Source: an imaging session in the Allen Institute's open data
# Between the pictures: suppression, rebound and a fading trace in mouse visual cortex

For an hour, a mouse watched familiar photographs flash on a screen while 1,480 neurons were recorded in its primary visual cortex. On average, those neurons were hardly more active than when the screen was blank. Three of the eight pictures, when repeated to the still mouse, actually turned the population down. What the flashes mainly changed was which cells were active, and when.

Much of the action came after each picture had gone. Most cells dipped and then rebounded. In that rebound, about one cell in eight became more active than it had been during the picture, usually for one picture only. These cells stayed on until the picture came back, and then fell. Above them, in layer 1, a group of interneurons was held down by the stream of flashes and rose whenever it paused.

## The circuit and the experiment

Primary visual cortex (V1) receives signals from the eye through the thalamus, chiefly in layer 4, and passes them up to layers 2 and 3. Most neurons there are excitatory. Layer 1, at the surface, contains only scattered inhibitory cells, which lie among dendrites and long-range axons carrying feedback and arousal signals.

This male mouse, nearly five months old, made the calcium indicator jGCaMP8s in neurons of all types, tethered to ribosomes to concentrate it in cell bodies. Eight planes, each 400 µm wide, were imaged 9.5 times a second. The top plane, 40 µm deep, held 46 layer 1 cells. The other seven, from 87 to 315 µm, held 1,434 "deeper cells" in layer 2/3 and perhaps the top of layer 4. Activity is given as percentage change in fluorescence (ΔF/F), and differences as percentage points. Population averages refer to the deeper cells.

The task was the Allen Institute's standard change detection, with the pictures used in training. One picture appeared for a quarter of a second, followed by half a second of grey, over and over. Licking when it changed earned water. On 129 occasions a flash was omitted. Five minutes of grey screen came before and after the task.

The mouse was engaged but impatient. It caught 98 of 103 changes, typically in 0.37 s, yet spoiled 826 of 950 trials by licking early. Once it had waited three seconds, it licked at 44% of repeats and 98% of changes. It sat still for 71% of flashes and ran slowly, at about 5 cm/s, for 17%.

A little screen light leaked into the detector, worth up to 2 points in a typical cell, and has been subtracted. All measurements below come from this one session.

## 1. Repeated pictures redistribute activity, and three of them lower it

The population averaged 4.0% during the task and 3.9% on the grey screen. Raw brightness changed by less than 1% when the task began or ended.

Within that steady total, single cells were highly selective. Some 387 cells (26%) were "picture cells": they were most active while a picture was on, and at least 10 points more active for it than for their typical picture. About 56 would qualify by chance. Three quarters of them favoured just one of the eight. They reached about 24% during their own picture and 4% during others.

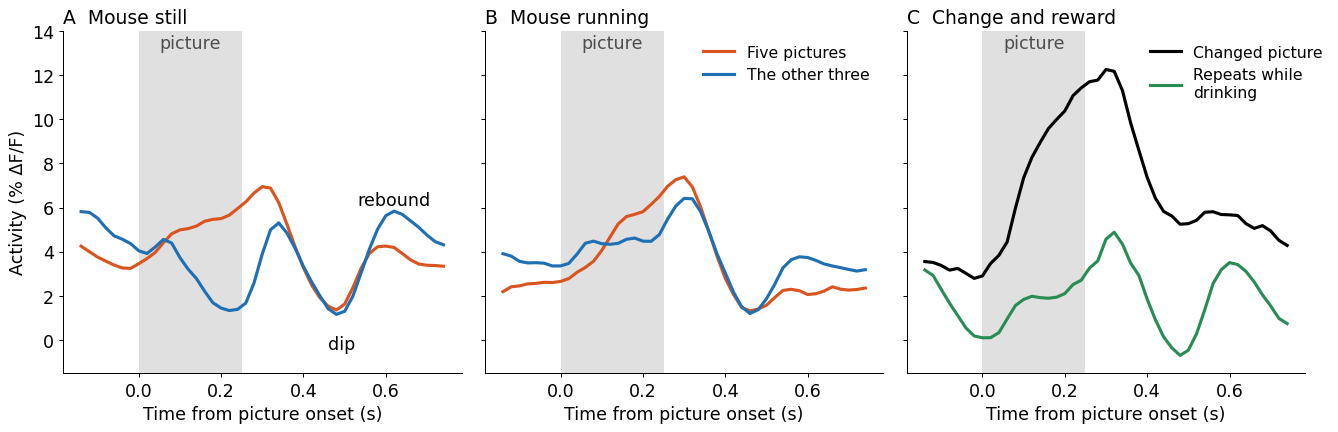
The pictures fell into two groups (panel A). In the still mouse, five raised the population by 0.7 to 2.4 points from the preceding gap. The other three lowered it by 2.6 to 4.2 points, to well below its grey-screen level, and did so in 35 of their 36 series of repeats. This suppression depended on context. On first appearing after a change, the same three pictures raised activity by 2.5 to 7.4 points. During running they no longer lowered it (panel B). All three leaked less light than the grey screen, but the leak cannot explain a fall that comes and goes in this way.

The likely explanation is a shifting balance. Each picture excites a few cells and recruits inhibition onto many. Repetition weakens the excitation, and for pictures that suit this patch of cortex poorly, inhibition then wins. Neither inhibition nor the content of the pictures was measured here, so this is an inference.

## 2. The end of every picture sets off a dip and a rebound

However differently the pictures began, they ended alike. In the still mouse, activity peaked about 70 ms after the picture vanished, reached a trough at 230 ms and rebounded at 370 ms. The fall was reliable in 93% of cells and the rebound in 78%. The fall measured 1.3 points in layer 1, about 3.5 in the middle planes and about 6 in the deepest two.

The trigger was the disappearance of the picture. Flashes varied slightly in length, and those that lasted 33 ms longer delayed the trough by 35 ms. The dip occurred without licking or running, and in 92% of cells it was larger in the cell body than in the surrounding tissue. Shared background may still add to the counts: with all of the surrounding signal subtracted, 64% of cells dipped and 51% rebounded.

Running left the dip intact but cut the rebound from 2.5 to 1.1 points. During drinking, about two seconds after a rewarded change, mean activity was halved and the rebound gave way to a second trough (panel C). The next picture cut that trough short, and on the 14 occasions when it was omitted, no prompt second rebound followed. The first peak and the rebound lay about 290 ms apart. That spacing corresponds to between 3 and 4 cycles a second, slower than the tongue's 5.5.

Electrical recordings in other mice show that visual stimuli evoke a 3–5 Hz oscillation in V1 that reduces responsiveness (Einstein et al., 2017). It has been tied to the loop between thalamus and cortex (Nestvogel and McCormick, 2022), and familiar stimuli evoke a similar rhythm strongly (Gao et al., 2021). The dip and rebound may be a cycle of this process, which would fit their growth towards the thalamic input layer. They were not a sustained oscillation, however, and the grey screen produced no clear rhythm at that frequency.

## 3. Gap cells signal the picture that has just gone

The rebound was not equal across cells. In 177 cells (12%), activity late in the grey gap exceeded activity during the picture, and was at least 10 points higher after one picture than after their typical one. About 15 would qualify by chance. Of these "gap cells", 83% favoured a single picture. They occurred at all depths below layer 1, and 64 of them doubled as picture cells for a different picture.

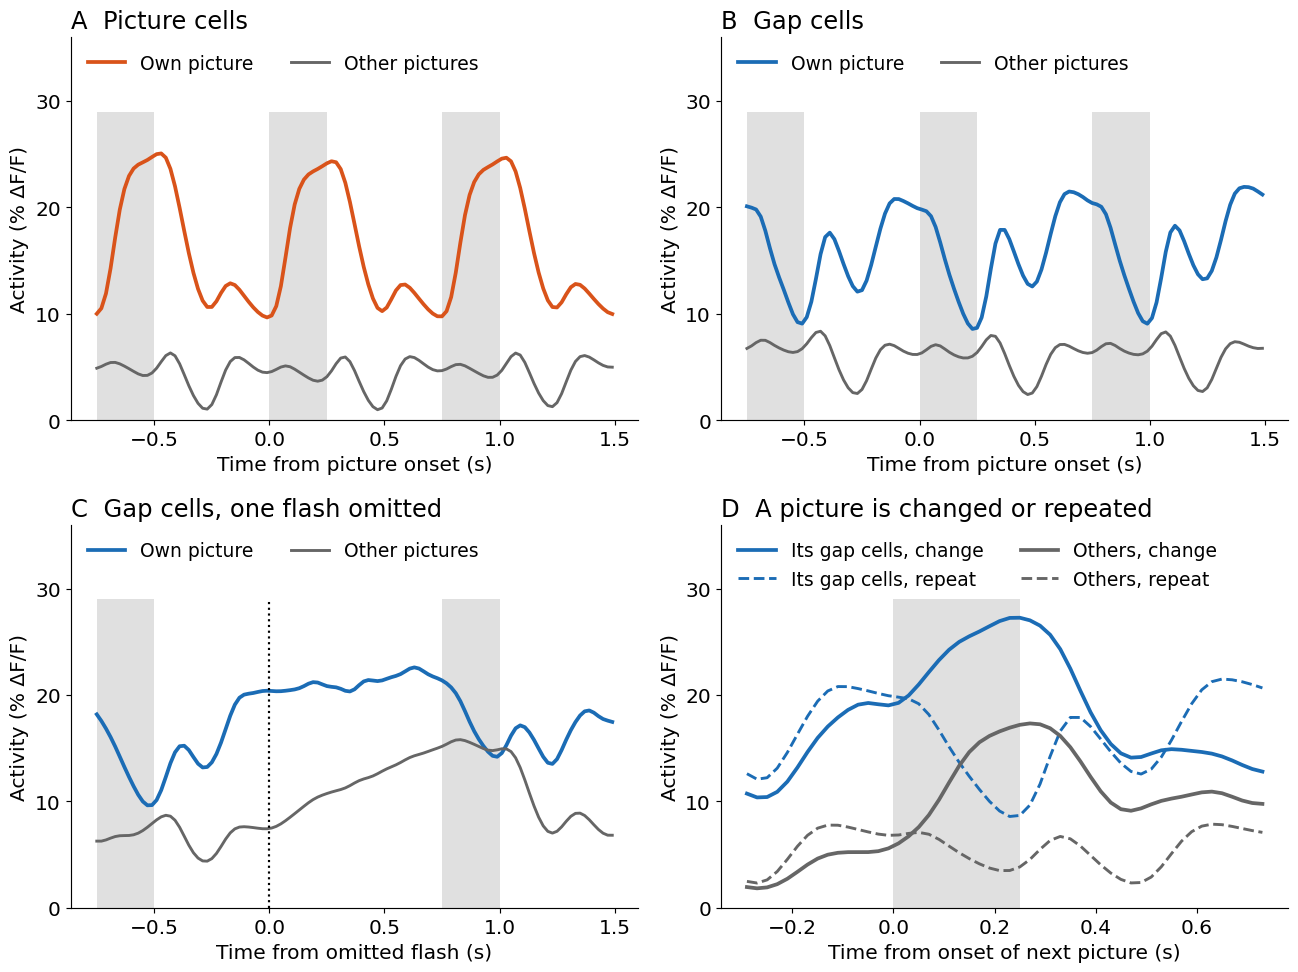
In the figure, shaded bands mark pictures, and all curves come from trials that played no part in choosing the cells. Picture cells rose with their picture and fell after it (panel A). Gap cells did nearly the reverse (panel B). They averaged 11% during their own picture, gave a brief response as it ended, dipped with the population, and then climbed to 22%. After other pictures they reached only 7%, the same as on the long grey screen.

A fading indicator cannot produce this second climb, and stray light cannot either, because the screen was the same grey in every gap. The preference was about twelve times larger in the cell bodies than in the tissue around them. It appeared after a single showing of the picture and held throughout the hour.

The three suppressive pictures accounted for 70% of gap-cell preferences but only 11% of picture-cell preferences. A picture that turned this patch of cortex down was therefore well represented a moment later. Brightness may matter here. Four pictures, including those three, leaked less light than the grey screen, and together they drew 85% of gap-cell preferences. For many gap cells, the return to grey may simply be a local brightening.

The whole population identified the preceding picture in 96% of gaps, against 99% while the picture was visible and 12.5% by chance. Gap cells were not the only carriers. Without them the figure was still 92%, though some of that may be lingering fluorescence. The trace was also short-lived. When a flash was omitted, gap cells held their level for the extra three quarters of a second, but cells tuned to other pictures drifted up towards them (panel C). About 1.2 s after the last picture, the usual gap pattern identified it only 40% of the time.

Funayama et al. (2015) described a late, orientation-selective response in mouse V1 beginning about 0.4 s after a flashed grating. There, however, early and late preferences tended to agree, whereas gap cells responded poorly to their own picture. A simple guess is that they respond to a negative afterimage: once the visual pathway has adapted to a picture, plain grey looks like that picture's opposite. Cells preferring the opposite would fire in the gap and be cut off when the picture returned. This would need no learning.

## 4. A change excites cells broadly, including those of the old picture

A changed picture raised the population by 7.1 points, against 0.6 for the repeat just before it. The difference was visible by about 90 ms, well ahead of the lick and the reward. Repeats that drew a lick at a similar delay raised activity by only 1.2 points, so licking is unlikely to be the cause.

Part of this is probably ordinary adaptation. Picture cells reached 38% on the first showing of their picture and 25% on later repeats. In models, depressing synapses can account for such responses and for much of the behaviour of mice in this task (Hu et al., 2021).

Gap cells shared in the rise (panel D above). A repeat of their picture pushed them down to 11%, whereas a different picture lifted them to 26%. That looks like a comparison between successive pictures, but most of it was not specific. On the same flashes, gap cells belonging to other pictures showed nearly the same contrast, 4% against 16%. The old picture's cells led the others by 13 points in the gap, by 7 during a repeat and by 10 during a change. Much of that remaining lead may be fading fluorescence.

There is thus little sign that gap cells single out a mismatch, and nothing here shows that the mouse used them. The strength of gap activity barely predicted whether the mouse would wrongly lick at the next flash (0.53, on a scale where 0.5 is chance and 1 is perfect).

## 5. The stream of flashes holds down part of layer 1

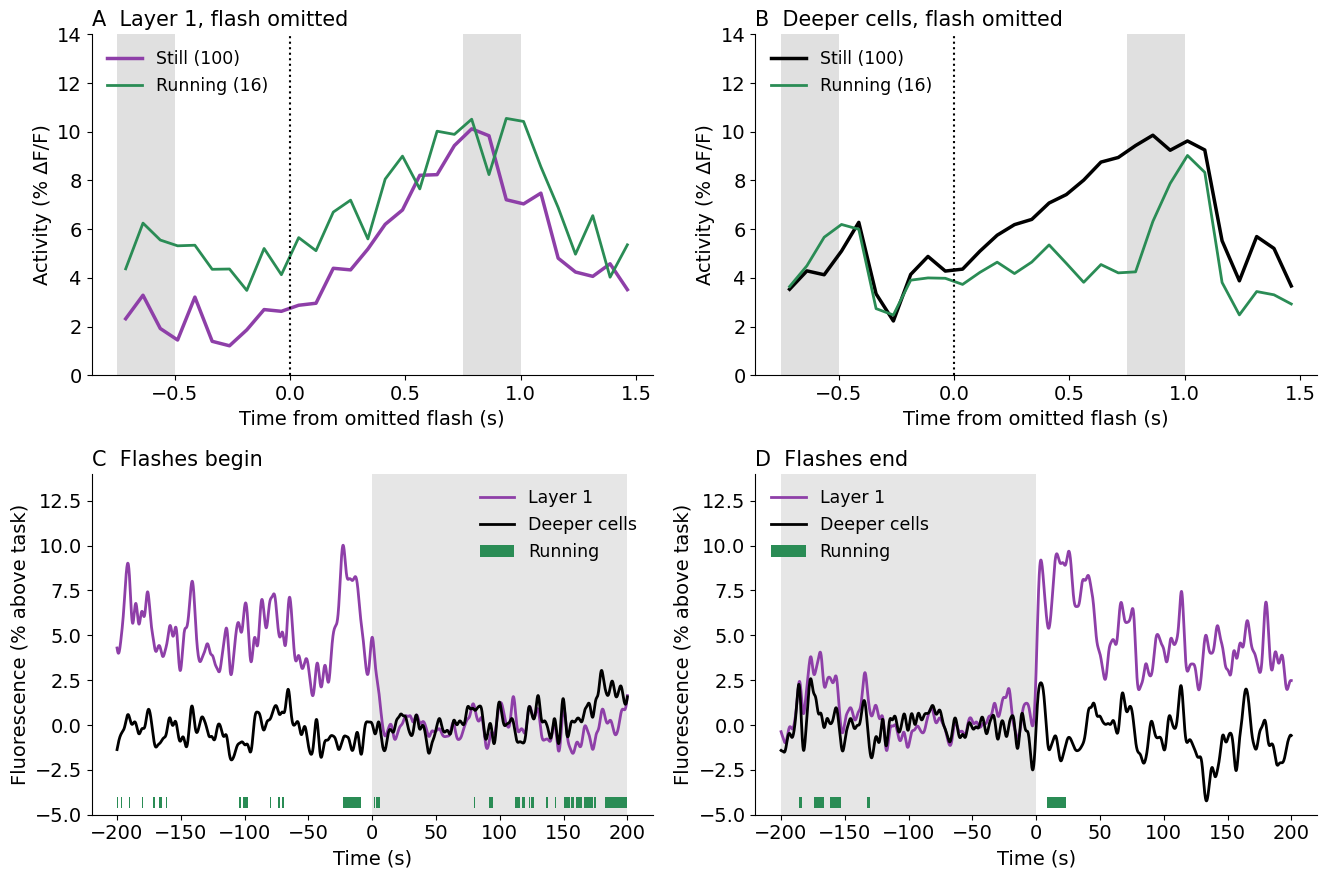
When a flash was omitted, activity climbed steadily until the next picture arrived. On a strict test, the climb was reliable in 22 of the 46 layer 1 cells (48%) and in 17% of deeper cells; a more lenient one gave 54% and 32%. In the still mouse it measured 6.0 points in layer 1 and 4.0 below. Running separated the two. Layer 1 still climbed by 4.6 points, whereas the deeper cells climbed by only 0.5 (panels A and B). Only 16 omissions occurred during running, so this contrast is tentative.

Such a ramp could be read as surprise at the missing picture. The start and end of the task suggest something simpler (panels C and D, with the task shaded). Layer 1 dimmed within seconds when the flashes began. It brightened when they stopped an hour later, and stayed bright for minutes. With the mouse still, these cells averaged 4% brighter on the grey screen at both boundaries, while the tissue around them changed by 0.1%. Each time, 13 cells were more than 5% brighter, and at most one was that much dimmer. Opposite steps at the two ends of the task rule out slow drift.

The layer 1 cells that ramped most during omissions were those that most preferred the long grey screen (rank correlation 0.84, compared with about 0.5 across all cells). Their omission response therefore looks like the first second of release from suppression. Release is not the whole story for deeper cells, which overshot to 8.7%, about twice their grey-screen level.

In other mice doing this task, inhibitory VIP cells are suppressed by familiar pictures and ramp up during omissions (Garrett et al., 2020). Spiking in visual cortex likewise ramps through an omission without marking the moment the picture was due (Nitzan and Buzsáki, 2025). Some of these layer 1 cells may be VIP cells or share their inputs, but their types are unknown.

## 6. Deeper cells rise with a small movement only while pictures are flashing

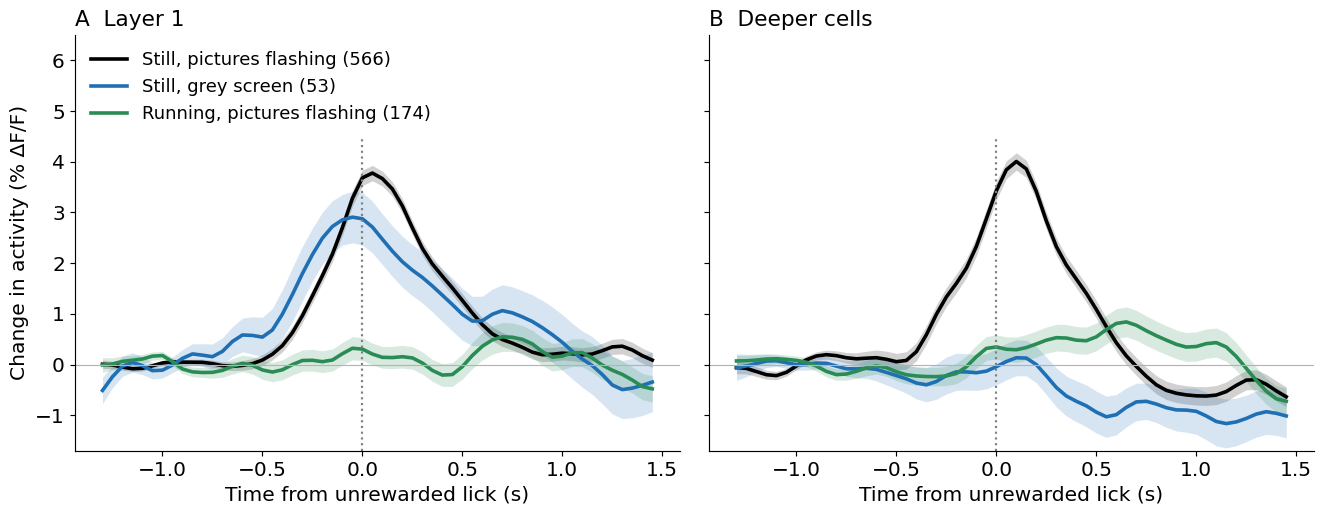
The mouse's impatience provided a natural experiment, because it licked in vain both during the task and at the blank screen. During the task, 566 such licks from rest came with a rise of 3.3 points above the usual response to the flashes. It was shared by 80% of cells and started about 0.3 s before the tongue reached the spout. When a lick coincided with the usual dip, the dip vanished. Activity at that moment was 6.4%, compared with 1.7% without a lick.

This does not look like V1 mistaking a repeat for a change. The response to the picture itself hardly predicted a false lick (0.51, where 0.5 is chance). Moreover, 78 twitches of the running wheel without any lick brought the same rise. Licks made while already running brought almost none (0.4 points).

On the grey screen, 53 licks with similar wheel movement left the deeper cells unchanged (−0.1 ± 0.3 points). Layer 1 responded in both settings, by 3.3 points during the task and 2.4 on grey. A signal tied to starting a movement thus reached the cortex either way, but the deeper population rose only during the task. One guess is that the signal briefly lifts the suppression imposed by the flashes, and on a blank screen has nothing to lift, although here too the deeper cells overshot their grey-screen level. Eye movements and the expectation of reward are untested alternatives.

Sustained running acted differently. It raised the population by 1.6 points during pictures and lowered it by 1.8 in the gaps, tilting the cortex from the past picture towards the present one. Picture cells rose from about 24% to 28%, while gap cells fell from 22% to 16%. Overall, 49% of cells were less active during running and 24% more active. The decreases were concentrated in upper layer 2/3, but counts of large calcium events did not reproduce that depth pattern, so it may be partly optical.

## 7. The blank screen shows a faint outline of the same groups

Large calcium events were equally rare with and without pictures. The average cell produced 1.9 a minute before the task, 2.0 during it and 2.1 afterwards. A typical event reached 53% and lasted about half a second, and probably reflected a burst of spikes. In each period the busiest tenth of cells produced 37–43% of the events. Cells largely kept their rank between grey screen and task (correlations near 0.7), although differences in brightness contribute to that.

Before the first picture of the session, cells that would favour the same picture already fluctuated together slightly more than cells that would favour different ones. Their correlations were 0.044 against 0.026 for picture cells, and 0.037 against 0.020 for gap cells. These pairs lay more than 40 µm apart sideways, and both differences exceeded all 500 random regroupings. The differences were no larger after the task, at 0.015 and 0.013.

Gap cells thus seem to form standing groups just as picture cells do, probably through shared inputs or mutual connections. Another hour of practice did not visibly strengthen them. Whether earlier training built them is a question for the same cells in a naive animal, or with pictures the mouse has never seen. If the afterimage guess is right, a new picture should have its own gap cells from its first showing.

